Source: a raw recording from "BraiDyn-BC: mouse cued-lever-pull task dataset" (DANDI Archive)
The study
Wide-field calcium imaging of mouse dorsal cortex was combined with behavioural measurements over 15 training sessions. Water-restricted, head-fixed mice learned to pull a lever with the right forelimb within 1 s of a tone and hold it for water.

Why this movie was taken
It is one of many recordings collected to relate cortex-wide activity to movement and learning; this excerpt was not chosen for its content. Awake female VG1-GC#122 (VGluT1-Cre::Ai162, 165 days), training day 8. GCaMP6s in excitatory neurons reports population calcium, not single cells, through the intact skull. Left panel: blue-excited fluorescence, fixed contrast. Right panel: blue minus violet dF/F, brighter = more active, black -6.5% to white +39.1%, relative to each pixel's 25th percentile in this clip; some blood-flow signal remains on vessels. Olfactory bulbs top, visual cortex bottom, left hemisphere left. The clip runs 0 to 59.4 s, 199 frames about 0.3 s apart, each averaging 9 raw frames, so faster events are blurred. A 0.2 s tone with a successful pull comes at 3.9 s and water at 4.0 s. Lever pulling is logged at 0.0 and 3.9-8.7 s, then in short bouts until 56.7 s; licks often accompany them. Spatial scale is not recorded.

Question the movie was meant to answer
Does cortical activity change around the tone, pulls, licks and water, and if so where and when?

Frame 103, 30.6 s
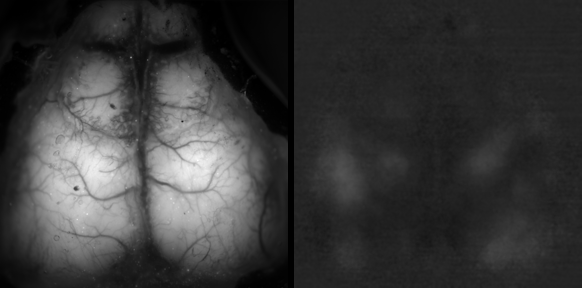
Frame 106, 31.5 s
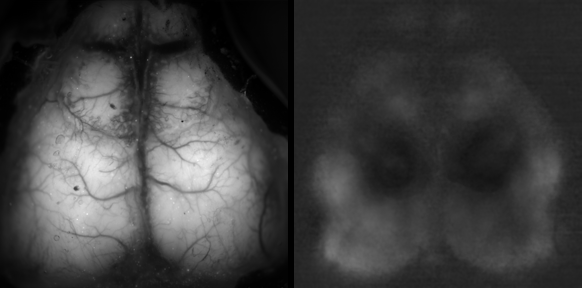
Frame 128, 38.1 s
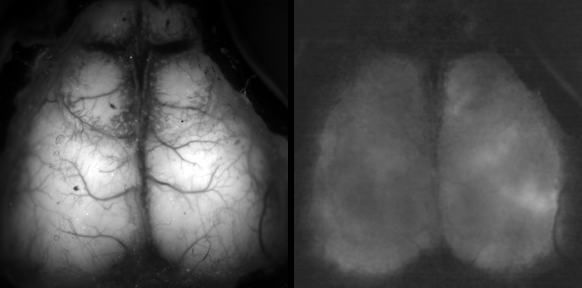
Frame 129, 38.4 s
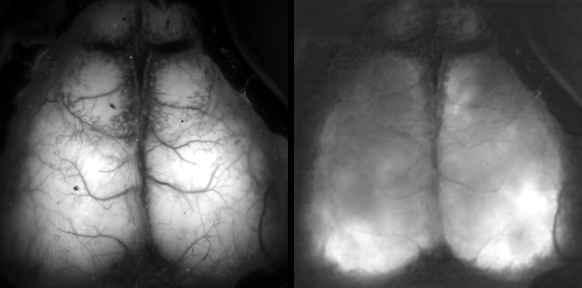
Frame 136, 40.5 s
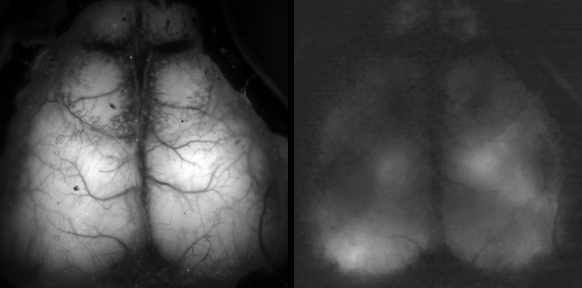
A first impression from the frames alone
One burst becomes a sustained posterior event, and a spared patch inside it fills in late. The frames show posterior cortex staying near the top of the measured range from 38.4 to beyond 39.0 s while frontal and left anterolateral cortex fall. A dimmer island within right posterior cortex at 38.4 s fills by 39.3 s, and a dim left island becomes the brightest cortex by 39.3-39.6 s. Sensor decay cannot give a late local rise, so firing there probably continues and is recruited late. Inference: surrounding areas invade probable primary visual cortex after initial inhibition, or a visual input or afterdischarge-like event holds the region active.

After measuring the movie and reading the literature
A long flare in the mouse's visual cortex
One of five strong flashes at the back of this mouse's cortex in one minute lasted about 1.2 to 1.5 seconds instead of about 0.6, with a small left patch peaking last, while the matching dim patch on the right only faded along with its surroundings; the cause is unknown.

Four of the five large posterior bursts in this minute are flashes with 0.6 s half-widths, down to 8-21% of peak after two frames. The fifth, at 38.4 s, holds for two to three frames and has half-widths of 1.5 s (left) and 1.2 s (right). The right panel clips, but the unclipped blue signal keeps the plateau. The same pixels lost 31-54% in one frame after the brief bursts and 0-8% here, so sensor decay alone does not explain it. Continued activity is inferred. Nine-frame averaging cannot distinguish it from a train of shorter flashes; the one-minute excerpt and 25th-percentile baseline set amplitudes, not the plateau.

The 'spared patch' is two things. The right dim spot is weaker than its ring in five of five bursts and none of 7,605 right pixels peaks late: its surround simply fades onto it. The left patch was active from the start (33.0% against 34.5%), dipped slightly and peaked at 39.3 s (35.3%) while its ring fell to 25.3%. The contrast step is the largest of 198, but the patch's own rise is ordinary (22 of 198 steps as large), and anterior cortex rises 5.4% in the same frame. This is persistence in one focus plus a shared increment, in one event. Invasion after inhibition is unsupported: patch and ring rise together and inhibition was not measured.

Sustained posterior activity is not unique. The same mouse on day 10 shows a 25% right posterior rise lasting 1.8 s at a rewarded pull, and the anaesthetised mouse has slow waves to 23%. Their onsets are slower, and no posterior peak among 48 in the five other movies has a late patch of similar size. That day-10 case speaks against an epileptiform reading and for movement or arousal, as do licks and pulls around this event. Against movement, 14 of 19 bouts here have under 10% posterior signal and flash timing is not tied to bouts (p = 0.25). I slightly favour movement or arousal prolonging a flash (0.45) over epileptiform-like discharge (0.35). Neither can be tested: no LFP, no video.

In the passages I read, the paper does not report the event; it says these mice lacked aberrant brief large activity, which these flashes make worth rechecking. The nearest paper opened is PMC5550430: drug-induced visual-cortex seizures that begin like interictal events and then persist. What is left as new is a single event with a late left focus. A 30 Hz survey of all this mouse's sessions would decide whether it recurs.

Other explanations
1. Epileptiform-like prolonged discharge, 0.35. For: recurrent brief flashes, fast bilateral onset like theirs (flashes 14-26% per frame, this 19-21%), 33-36% dF/F. Against: no electrophysiology; sustained posterior activity also occurs at an ordinary rewarded pull; authors report no aberrant activity. The decisive test (LFP or 30 Hz widths) cannot be run here.
2. Visual or light input, about 0.1. Task in darkness, headplate gaps blocked; no stimulus logged. Eye video absent, so not excluded.
3. Surround invades V1 after inhibition, about 0.05. Left patch and ring rise in the same frame, its dip is 2-3%, right patch never fills. Nothing measures inhibition.
4. Clipping or slow sensor decay alone, below 0.05. Clipping affects only the right panel; decay after brief bursts is fast.
5. Haemodynamics, below 0.05 as main cause. Implied violet change on unclipped pixels is about -0.5% at frame 129 and -7% by 133-134, nearly equal in all four ROIs, so it cannot make the left contrast, but it lowers blue late and shortens the blue-only widths. A midline vessel flush at 39.3 s is present.

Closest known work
Nearest: PMC5550430 (Rossi 2017; passages opened). Same: awake mouse visual cortex, widefield GCaMP, brief events (median 0.5 s) and longer ones that share an onset and then change spatially. Differs: picrotoxin-induced, LFP-verified, seizures last 8.6 s and spread; here 1.2-1.5 s, unprovoked, and the map contracts.
PMC5604087 (Steinmetz 2017; passages opened): large brief symmetric flashes in GCaMP6 lines, mostly anterolateral, occasionally visual. Ai162 is not in the passages I read (Slc17a7-Cre;Ai95 0/7; Slc17a7;Camk2a;Ai93 1/5).
Source paper PMC12307678: VISp activity follows pupil size in its example session.
PMC5223162 and PMC6510533: seen in search only.
Left as new: one event with a late unilateral focus in this genotype; no new mechanism.

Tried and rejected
Right-panel peak ranking: clipped. Right patch filling: no rise in unclipped blue. Motion and repeated frames: none. My earlier statement that longer posterior rises elsewhere were clearly smaller used the clipped right panel; blue gives 24.6% against 32.0%, so it is withdrawn. My earlier 3.4 SD for the left rise is spatial and the site was chosen after looking; in time the island's own step is ordinary (22 of 198). A broader late-rise measure (smoothing 3 px) put its maximum at a midline vessel, not the island, and a simple late-rise fraction flagged slow rises (main frame 100 right; day 10 frame 166 left). Flash-to-bout timing: p = 0.25. The paper id I tried for Ai162 was not open. Searches 21-23 and 28 gave no closer case.

